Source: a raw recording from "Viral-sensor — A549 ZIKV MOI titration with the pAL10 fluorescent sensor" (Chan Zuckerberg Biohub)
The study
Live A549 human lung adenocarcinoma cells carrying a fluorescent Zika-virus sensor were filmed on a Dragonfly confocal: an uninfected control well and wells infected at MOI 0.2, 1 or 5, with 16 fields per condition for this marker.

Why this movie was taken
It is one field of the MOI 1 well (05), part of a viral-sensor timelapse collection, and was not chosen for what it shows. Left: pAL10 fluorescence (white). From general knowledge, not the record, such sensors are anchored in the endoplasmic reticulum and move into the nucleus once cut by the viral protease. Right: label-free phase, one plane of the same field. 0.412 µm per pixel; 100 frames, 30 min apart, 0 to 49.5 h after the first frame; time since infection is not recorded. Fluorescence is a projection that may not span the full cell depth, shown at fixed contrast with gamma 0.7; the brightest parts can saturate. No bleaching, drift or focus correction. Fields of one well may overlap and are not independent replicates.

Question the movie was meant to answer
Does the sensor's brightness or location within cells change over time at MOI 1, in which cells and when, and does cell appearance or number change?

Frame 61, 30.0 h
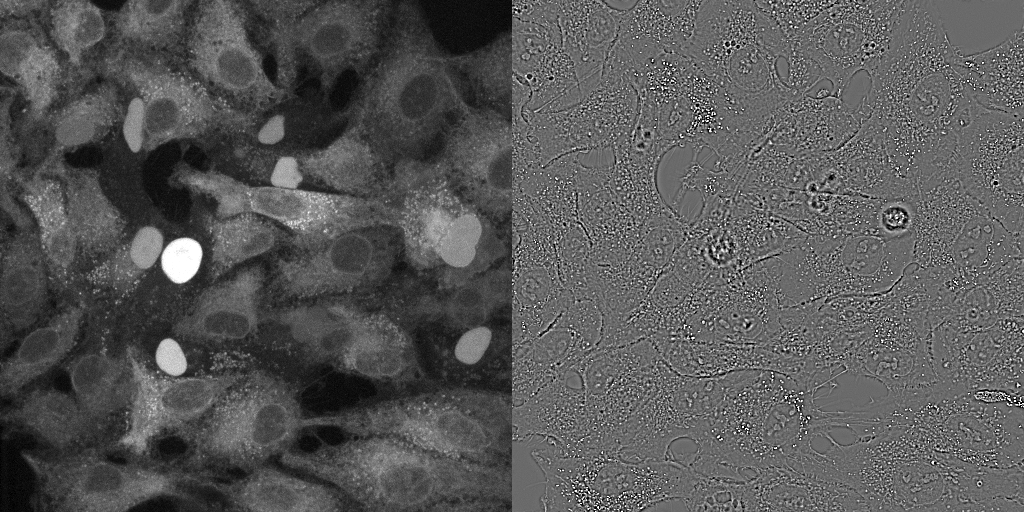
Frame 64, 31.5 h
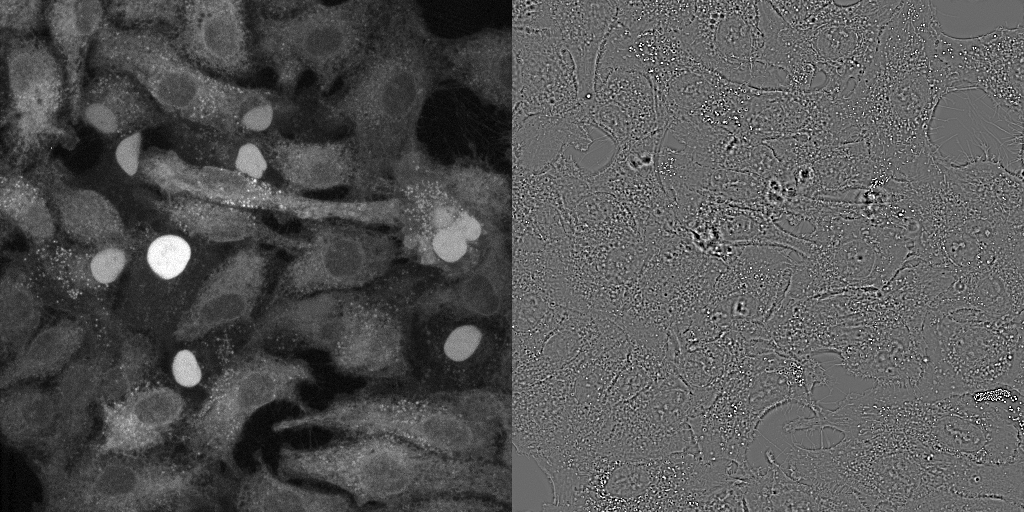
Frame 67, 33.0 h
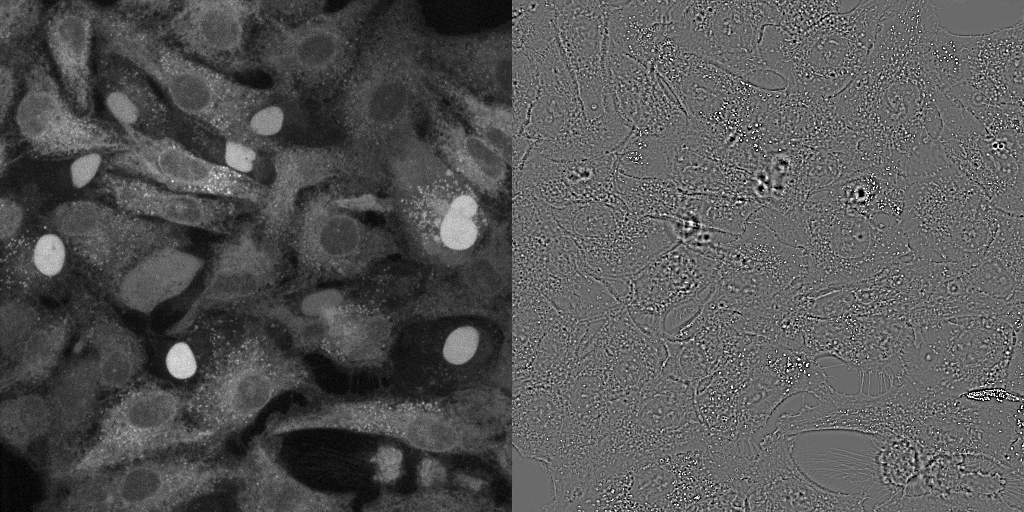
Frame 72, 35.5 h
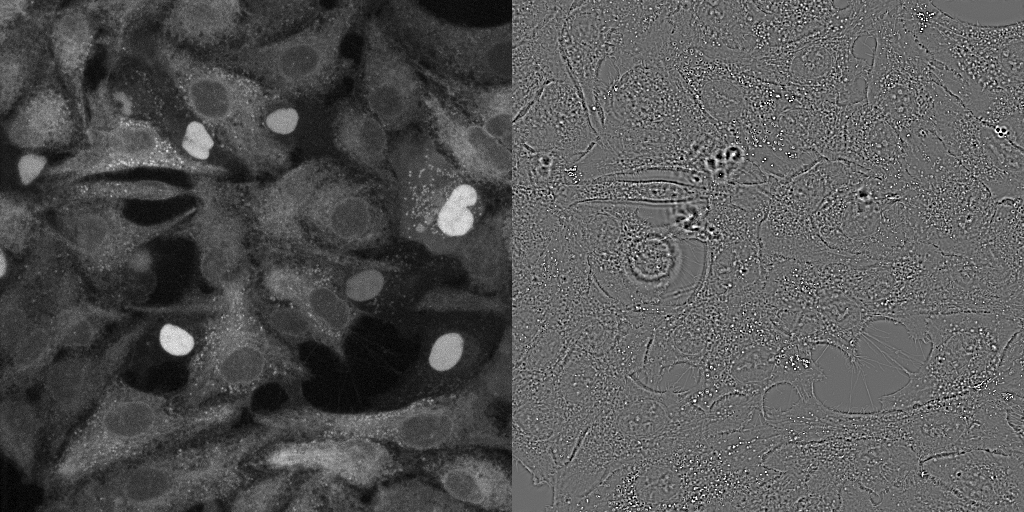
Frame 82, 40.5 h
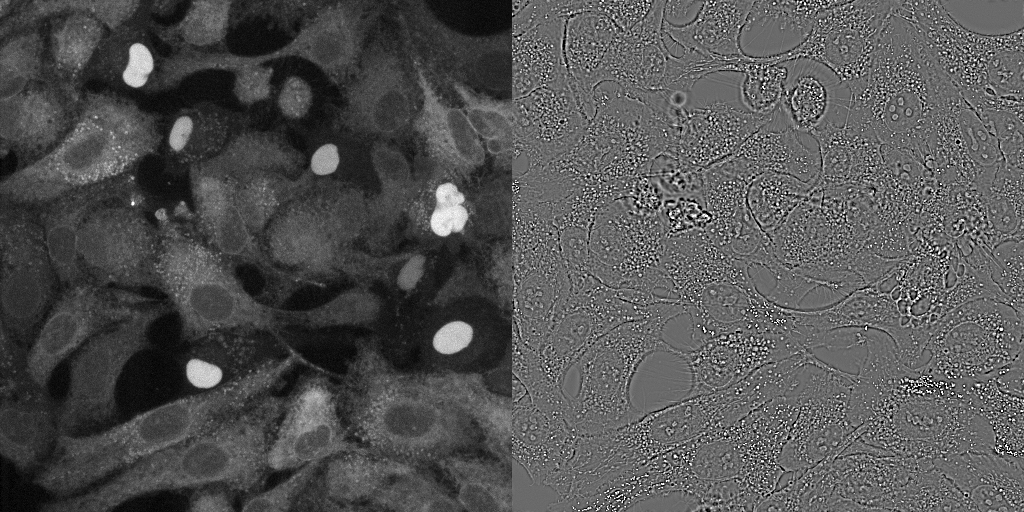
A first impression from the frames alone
A converted cell loses its nuclear barrier while still flat, and only then rounds and dies without dividing. Seen: the sensor is confined to a bright oval nucleus at 31.5 h (and at 32.0 h per the notes). By 32.5 h it evenly fills a broad, angular, still-spread cell with no nuclear outline or chromosome-shaped shadow. The cell shrinks to an oval by 33.0-33.5 h and a small round body by 35.0 h, develops a condensed bright core at 36.5 h and leaves intense fragments by 38.0 h. Dividing neighbours in this movie are already compact when they show a sensor-free chromosome centre. Established: envelope breakdown in mitosis normally accompanies rounding. Inference: this order suits interphase nuclear rupture, or loss of nuclear import or permeability control late in infection, with the plasma membrane holding for hours. Entry into a catastrophic mitosis remains possible because frames are 30 min apart. This nucleus had also been strongly flattened at 19-22 h, so earlier envelope damage is a speculative contributor.

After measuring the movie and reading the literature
Flat sensor release was probably cell division starting
One infected cell that seemed to burst its nucleus while still flat was probably starting to divide, because six of six other infected cells seen releasing the sensor in the same way went on to split in two, whereas this one gathered the sensor into a misshapen body and died.

No DNA or envelope marker was filmed and frames are 30 min apart, so what follows about mitosis in this one cell is inference.

Seen: the infected cell holds its cleaved sensor in a smooth, very bright nucleus until 32.0 h. Half an hour later sensor evenly fills a broad, flat cell with roughly the same total signal. The fluorescent area then falls from about 808 to 157 µm² by 35.0 h, and phase shows a haloed sphere. The reader took loss of the barrier before rounding, without dark chromosomes, as interphase nuclear failure.

Neighbouring fields argue against that. In two other MOI 1 fields, six converted cells release sensor while still spread, and six of six then contract and split; one was checked in phase, where a sphere becomes two cells. Five give two sensor-bright nuclei, one pair unequal; the sixth shows only one. Release in a flat cell is thus compatible with ordinary mitotic entry at this sampling. That the envelope becomes permeable at mitotic entry and nuclear contents mix is established. Compact neighbours were an uneven comparison: they carry ER-bound sensor, excluded from the chromosome region (0.41 of surroundings), whereas released sensor fills fully diffuse cells (2nd percentile/median 0.85-0.96 in the spread or round stages measured).

Some measurements do not help this reading. This cell was the flattest. It lacked the residual nuclear outline that three comparators show in their first leaky frame. Two of six comparators were not caught as a clear sphere before splitting. Its diffuse stage looks longer (4.0 h against 1.5-2.5 h), but at 35.5-36.0 h the projection misses most of the raised cell, so only 2.5 h is secure and a longer mitosis is not established.

What does differ is the end. At 36.5-37.5 h the cell respreads and sensor gathers into a lobed body with a satellite while the cytoplasm dims. I read this as a nucleus reforming after a failed mitosis (about 60%). Fragments follow at 38.0 h, about 1.5 h later. A separate dim body means uneven cleavage cannot be excluded. Two other converted cells that die show no flat, filled frame first.

All comparators come from one well and fields may overlap. The MOI 0.2 field had few converted cells and no such event; the uninfected field cannot test it.

The record has no paper. A like reporter in A549 was published with death timing, and failed mitoses in Zika-infected neural progenitors are known. What remains is one abnormal case and a practical caution: brief loss of nuclear sensor can mark mitotic entry, so it should not be scored by itself as rupture.

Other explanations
1. Interphase nuclear rupture or late loss of the import barrier, then death (first reader): about 8%. For: flat at escape; no clear division; the cell dies. Against: 6 of 6 look-alikes split; the cell becomes a haloed sphere, respreads and re-concentrates sensor. Decisive test (DNA and lamin markers at 1-2 min) cannot be run here.
2. Apoptosis with early leakage: about 4%. For: terminal blebs and fragments. Against: 2 other converted cells that die (main frames 82-83, other5 64-65) go from bright nucleus to fragments with no filled flat frame, though a stage under 30 min would be missed; 5.5 h separate escape and fragmentation here.
3. Flattening at 19-22 h weakened the envelope: not testable. The nucleus recovered a smooth oval and kept sensor about 10 h longer.
4. Projection, splice or overlying cell: under 1% for the release itself. Signal is about conserved, frames are continuous and neighbours unchanged. Projection does affect the later disc size and the duration.

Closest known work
Nearest: PMC5850402 (opened by passages), ZIKV-cleavable ER-tethered NLS-GFP in A549, live every 10 min, with translocation and death timing. Same type of sensor and cell; it names mitosis as a future use, and the passages read do not describe sensor release at mitotic entry.
PMC5180086 (opened by passages): live H2B-mCherry neural progenitors with ZIKV; abnormal mitoses, micronuclei, complete loss of progeny and progeny death, abnormal mitoses more frequent than in mock. Same kind of outcome; other cells, DNA labelled, quantified.
PMC5778756 (opened by passages): nuclear permeabilisation mixes nucleoplasm and cytoplasm at mitotic entry, in HeLa kept flat by Rap1*. Supports release in flat cells; uninfected, flatness forced.
PMC9640912 (opened by passages): cleavable NLS reporter with DENV in U2OS; the passages read report no mitotic release.
PMC7354628 (opened by passages): NS2B3 protease degrades nucleoporins in Huh-7; basis for rival 1, not sudden release in live cells.
Left as new: only the practical note that a cleaved sensor of this kind disperses in spread cells before they split (7 cells, one well), and one such cell that then dies.

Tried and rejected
Rejected on re-check: my earlier statement that this cell's diffuse stage was longer than in comparators (4.0 h against 1.5-2.5 h), because projection misses most of the cell in frames 72-73 and the secure span is 2.5 h. An abrupt-loss detector found the seeded event and most comparators; its control-well hits were bright ER patches (inference from a check, no converted nuclei seen), so it gives no control rate. The event at the lower edge of other5 (frame 71) was found by eye. Segmentations that leaked or failed were not used (main 75-77, other5 71, 74, 77; a check: other2 82). A check included a mistyped frame number, shown as frame 100 and ignored. A missing chromosome shadow was rejected as evidence against mitosis because dividing converted cells also lack one. Not run: an uninfected or MOI-matched rate of mitotic failure, phase checks of the other five comparators, and a test of field overlap.

